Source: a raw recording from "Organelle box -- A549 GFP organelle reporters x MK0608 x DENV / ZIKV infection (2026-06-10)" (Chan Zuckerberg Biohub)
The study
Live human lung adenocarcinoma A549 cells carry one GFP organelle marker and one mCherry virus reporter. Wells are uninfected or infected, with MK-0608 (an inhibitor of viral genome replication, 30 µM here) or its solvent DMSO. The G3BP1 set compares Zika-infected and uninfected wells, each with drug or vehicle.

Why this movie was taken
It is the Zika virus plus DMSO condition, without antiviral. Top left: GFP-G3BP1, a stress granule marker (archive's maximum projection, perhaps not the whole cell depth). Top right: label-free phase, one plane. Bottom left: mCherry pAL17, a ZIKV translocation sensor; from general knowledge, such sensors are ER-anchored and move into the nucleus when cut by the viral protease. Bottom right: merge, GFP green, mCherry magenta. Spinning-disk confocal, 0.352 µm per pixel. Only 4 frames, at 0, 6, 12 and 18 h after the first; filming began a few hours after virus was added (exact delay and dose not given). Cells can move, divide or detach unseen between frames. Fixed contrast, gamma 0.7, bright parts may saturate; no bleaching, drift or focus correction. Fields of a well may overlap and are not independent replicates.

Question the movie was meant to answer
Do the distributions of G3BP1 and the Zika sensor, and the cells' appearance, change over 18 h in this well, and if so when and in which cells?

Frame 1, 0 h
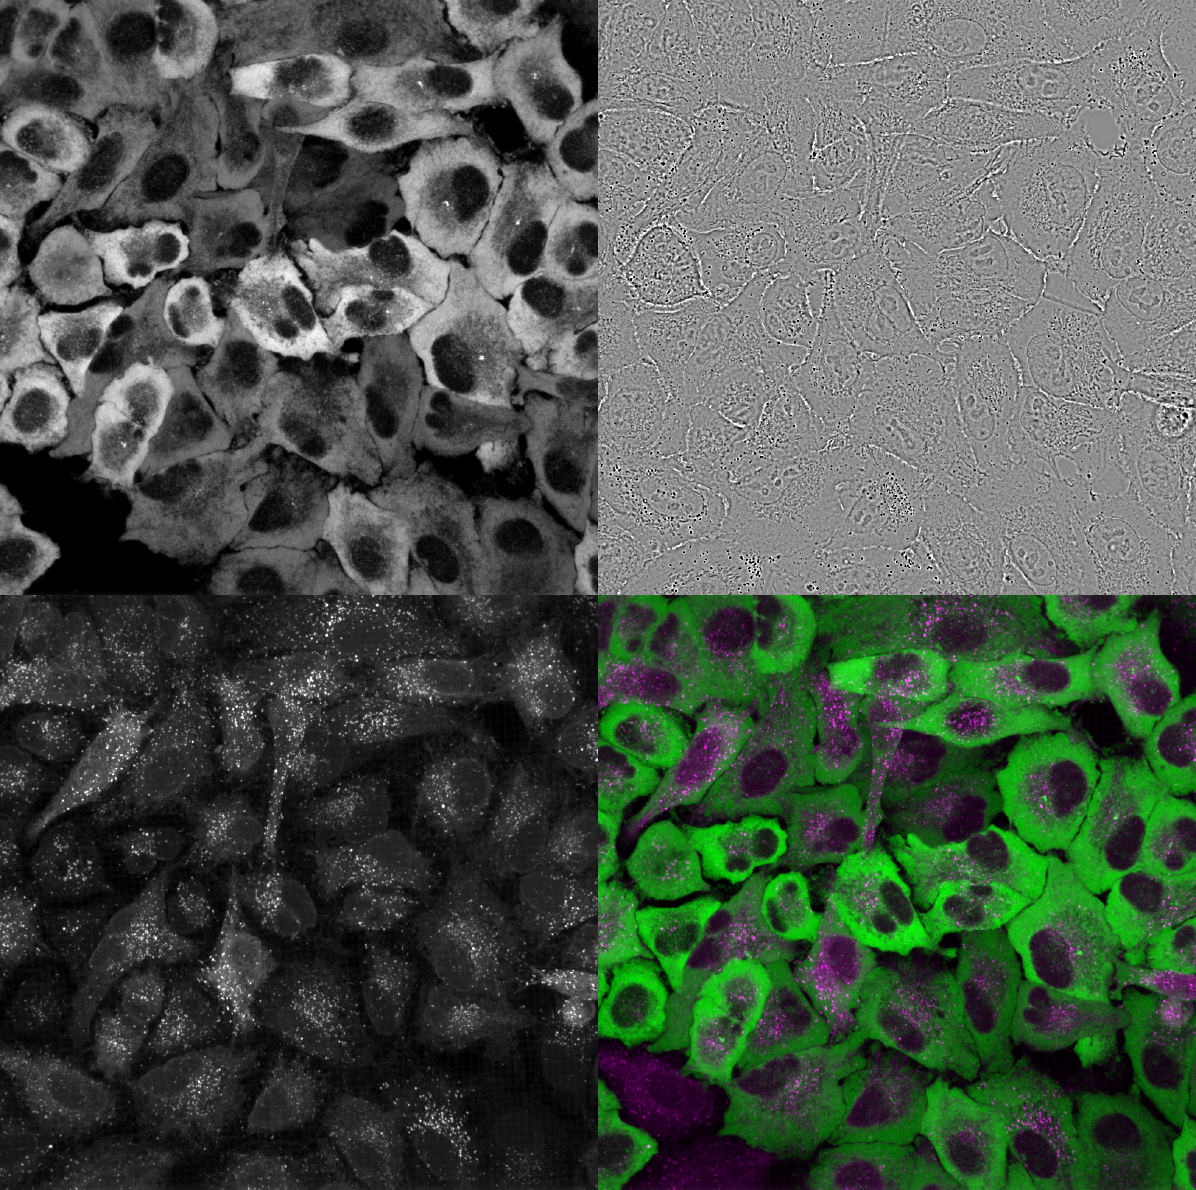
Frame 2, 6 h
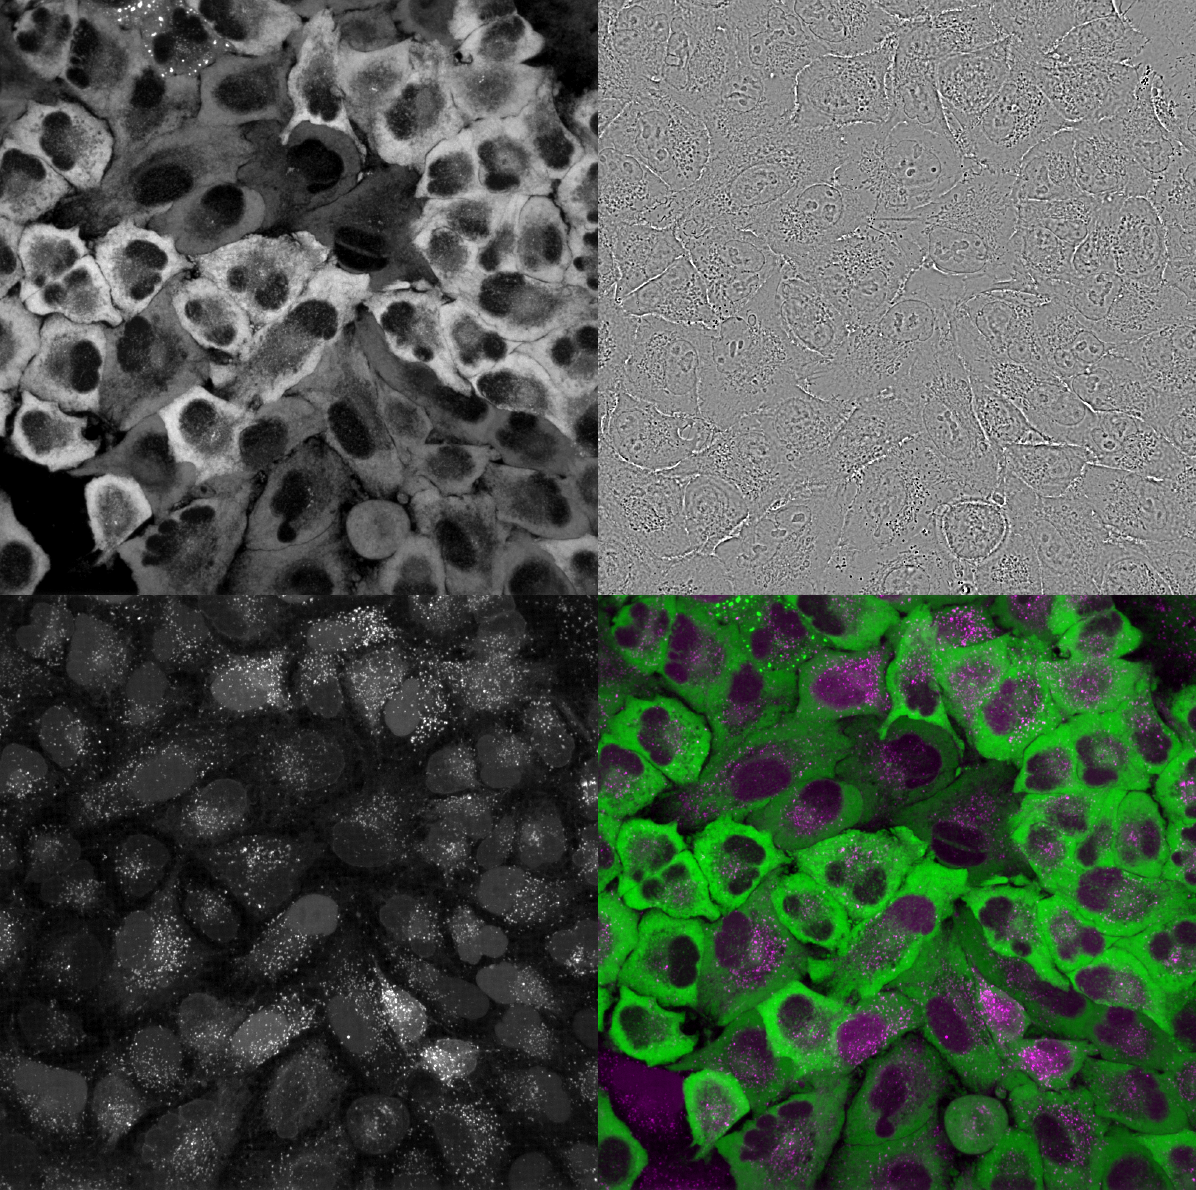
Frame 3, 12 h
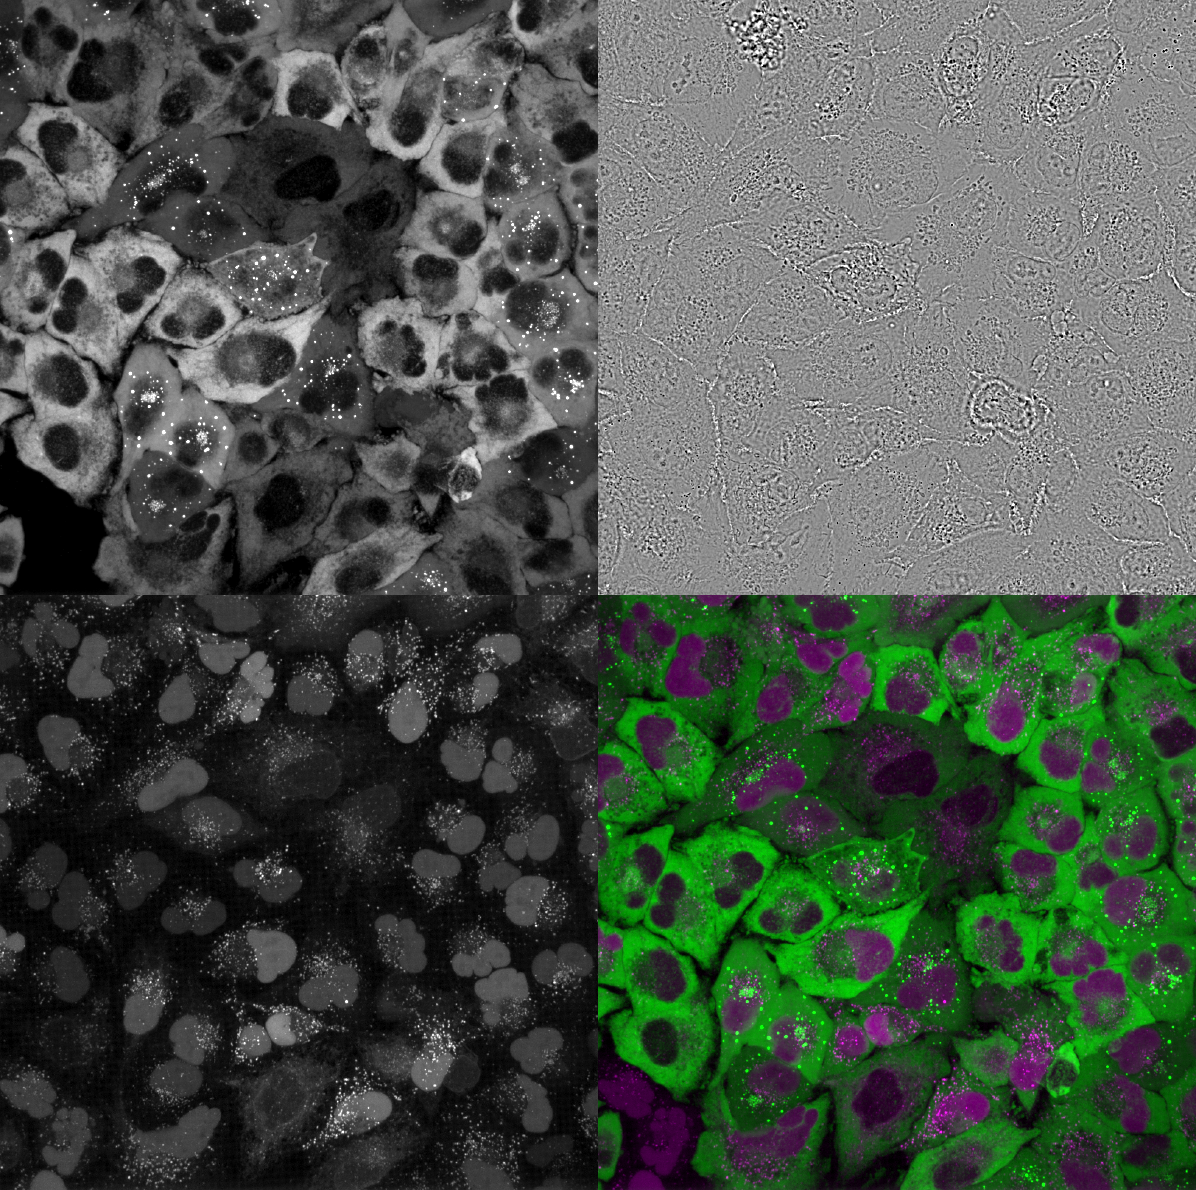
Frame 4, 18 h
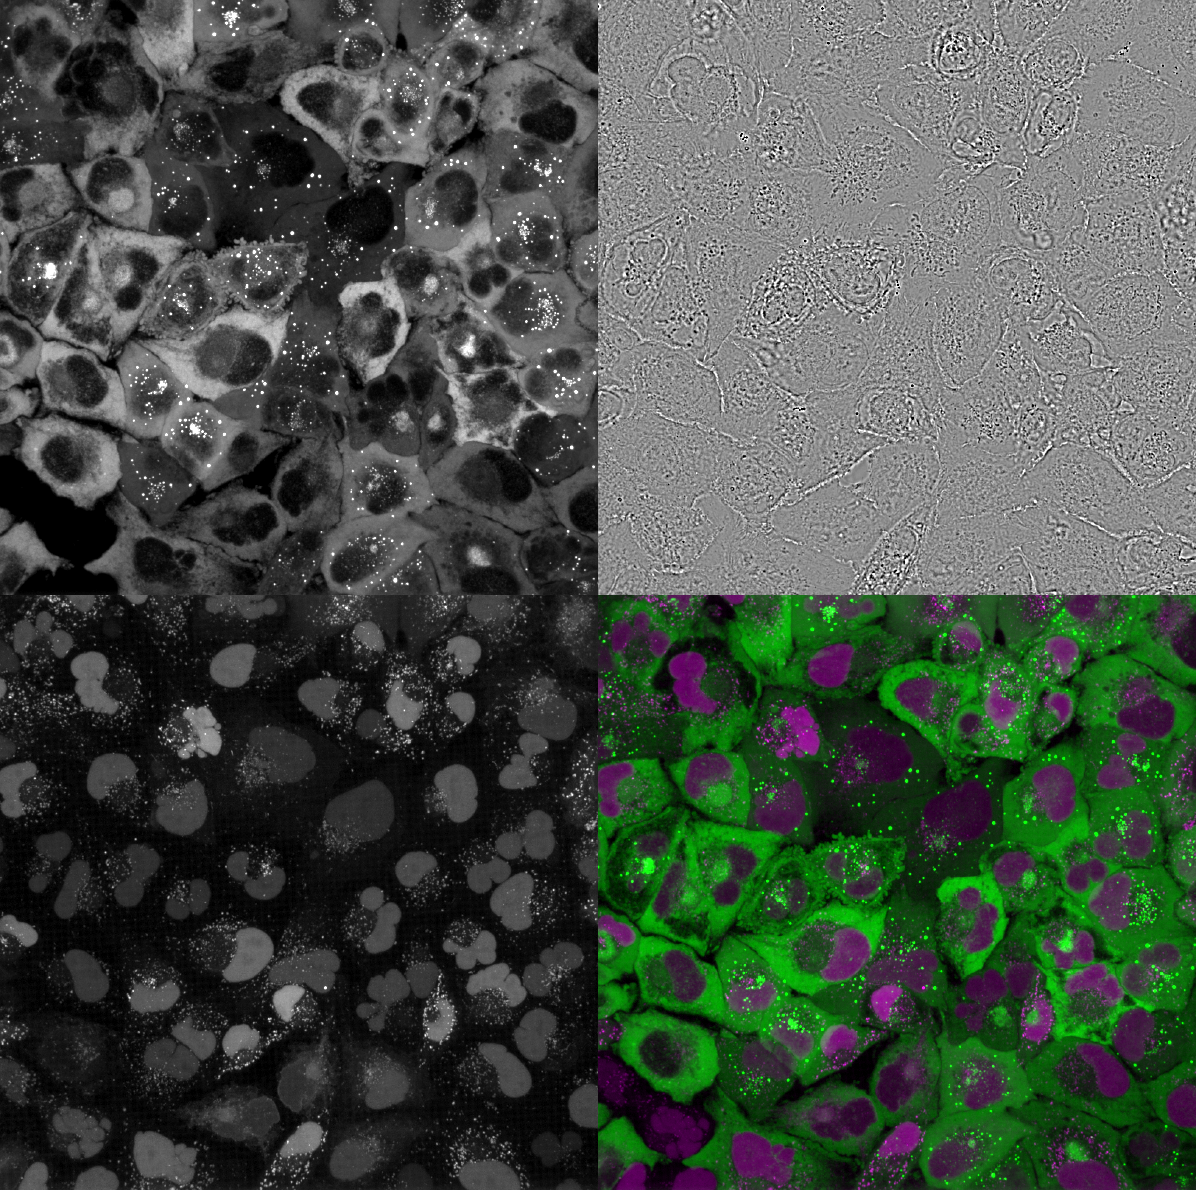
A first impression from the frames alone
A faint juxtanuclear G3BP1 body appears before condensation in some individual cells. At 12 h several cells with otherwise diffuse G3BP1 hold a rounded, faintly G3BP1-filled body in the nuclear indentation, and in a few it has a brighter centre. Cells in matching positions at 18 h have diverged. One at the left has a bright juxtanuclear mass plus peripheral granules, its neighbour keeps a smooth body with a brighter core, and a third has granules and a frilled edge. This suggests the body precedes condensation rather than being gathered stress granules. It could be a replication-organelle zone or centrosomal aggregate that recruits G3BP1 and later solidifies. Identity by position across 6 h is probable, not certain.

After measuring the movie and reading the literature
G3BP1 fills a Zika-associated spot beside the nucleus
In 12 hand-picked Zika-infected cells from one field, a pocket beside the nucleus that held no more of the stress-granule protein G3BP1 than the cytoplasm at 12 h held clearly more in 7 at 18 h (5 compact bodies, 2 granule clusters), while bodies like these were not noticed by eye in two uninfected fields and one drug-treated field.

Zika replicates on remodelled ER that collects beside the nucleus. Some infected A549 cells show a rounded zone in the nuclear indentation among sensor puncta. Did the G3BP1 seen there at 18 h condense in place, or was it gathered from stress granules? First, the tests that would decide this are missing: no ER, dsRNA or centrosome marker, no fine time-lapse, no photobleaching, and no working blinded count of faint bodies in controls.

What is seen comes from twelve hand-picked zones in one field, paired between 12 and 18 h by position, nuclear shape and sensor level. At 12 h the body is not enriched: 11 of 12 hold 0.34-0.75 of nearby cytoplasm, one equals it. At 18 h 7 of 12 clearly exceed it. Two of those seven are granule clusters, leaving five compact bodies. The other five did not clearly pass cytoplasm, and two lost signal. Absolute body signal rose in 10 of 12 while cytoplasm fell in all 12 and in-body sensor fell in all 12. On average the centre gains most, though three zones had no peak at 18 h. Cell J shows faint zone, brighter centre, then bright mass over three frames.

Neighbours therefore diverge, as the first reader said. Bright bodies recur in two more fields of the same well and were not noticed by eye in two uninfected fields or one MK-0608 field. A crude blob count rises only in the infected vehicle fields, over a sizeable background; two other automatic scores failed to separate conditions. A faint, rougher zone of similar level exists in uninfected cells, one with a bright central speck, so the faint stage is not specific. Maximum projection could alter faint levels, and one mass is clipped; selection by eye makes 7 of 12 a description, not a frequency.

The best reading, inferred, is a replication compartment or aggresome-like structure at the centrosome that later accumulates G3BP1 in some cells. Granule gathering remains a serious rival, though four of four granular cells followed from 12 h stayed granular and four compact bodies had few or no granules. Solidification is untested.

No paper accompanies the record. The nearest opened paper reports G3BP1 with Zika dsRNA in fixed Huh7 cells (PMC6613768); another saw no enrichment at replication organelles in A549 RNase L-knockout cells (PMC10830107). Centrosomal, caged or toroidal compartments are known (PMC13288479; PMC13517270). Only the time order and the divergence between neighbours were not found, in a limited search, and they rest on one field of one well.

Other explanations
1. Gathered stress granules (about 35% as a main route to compact bodies). FOR: 2 of the 7 bright sites (D, H) are granule clusters, A has granules beside its mass, and 6 h gaps can hide merging. AGAINST: B, F, I and J are compact with few or no granules; four granular cells followed by position, (150,395), (200,437), (548,312), (575,385), stayed granular from 12 to 18 h, 4 of 4. Both fates may occur.
2. Aggresome of misfolded or overexpressed GFP-G3BP1 at the centrosome (about 25%, overlaps the main explanation). FOR: tracked bodies were chosen mostly in bright-cytoplasm cells; ZIKV induces aggresome-like clusters in A549. AGAINST: none noticed in similarly bright uninfected cells. Untested: no aggresome dye or vimentin.
3. Normal perinuclear zone seen against a dark nucleus. Explains much of the FAINT 6 h and 12 h appearance: uninfected zones have similar level (0.53 centre). Does not explain compact bodies above cytoplasm.
4. Thickness, rounding or dying cells raising the projection (about 15%). FOR: D and neighbours are ruffled or vacuolated in phase. AGAINST: F lies in an intact-looking cell; the rise is local; in-body sensor falls in 12 of 12.
5. Wrong identity across 6 h: unlikely for the set, possible for single cells.

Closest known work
NEAREST: PMC6613768 (opened, passages): fixed Huh7, ZIKV, 24 h; G3BP1 colocalises with dsRNA, some with NS5, and with E; co-sediments with replication complexes. Same: G3BP1 at ZIKV replication sites (Fig. 5A caption suggests a related picture; figure not seen). Left as new: only the time order within a cell (below cytoplasm at 12 h, above at 18 h in 7 of 12) and the divergence between neighbours.
PMC10830107 (opened): A549 RNase L-KO, ZIKV 24 h; about 10% of cells with canonical SGs, viral RNA depleted from them, G3BP1 not enriched in replication organelles. Agrees with the dim 12 h zone, disagrees with the bright 18 h bodies if these are the organelle.
PMC13288479 (opened, passages): WNV/ZIKV vesicles cluster at the MTOC as vimentin-caged aggresome-like bodies in A549; G3BP1 used there as an SG marker in WNV. Same site; no G3BP1 filling in the passages read.
PMC10754076 (opened, passages): live ZIKV main replication compartments form by converging ER clusters; no G3BP1 passage returned.
PMC13517270 (opened, passages): ZIKV compartment around the centrosome, toroidal 96%; no G3BP or stress granule match.
PMC12282152 (abstract only): an arterivirus recruits G3BP1 to replication sites without bona fide stress granules.

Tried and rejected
Adverse or failed: (a) a check nuclear-adjacent score and a check nuclear-concavity score did not separate infected from uninfected or drug fields; overlays show they picked cell edges, so they are uninformative rather than negative, but no automatic per-cell frequency exists. (b) A check body count was mixed: its looser count rose in infected fields (14 to 42, 16 to 43, 11 to 43) and not in controls, but its stricter count gave 9-14 in controls at 12-18 h against 14-26 in infected, with granules and specks included. (c) A check crashed. (d) A check's count has a background of about 11-22 per field and is not juxtanuclear-specific; its profile listing was truncated and redone in a check. (e) One of four uninfected zones had a bright centre (1.91). (f) E and L lost body signal; C, G, K did not clearly pass cytoplasm. (g) In-body sensor fell in 12 of 12. Rejected: the idea that the body starts as a G3BP1 enrichment (below cytoplasm in 11 of 12 at 12 h).

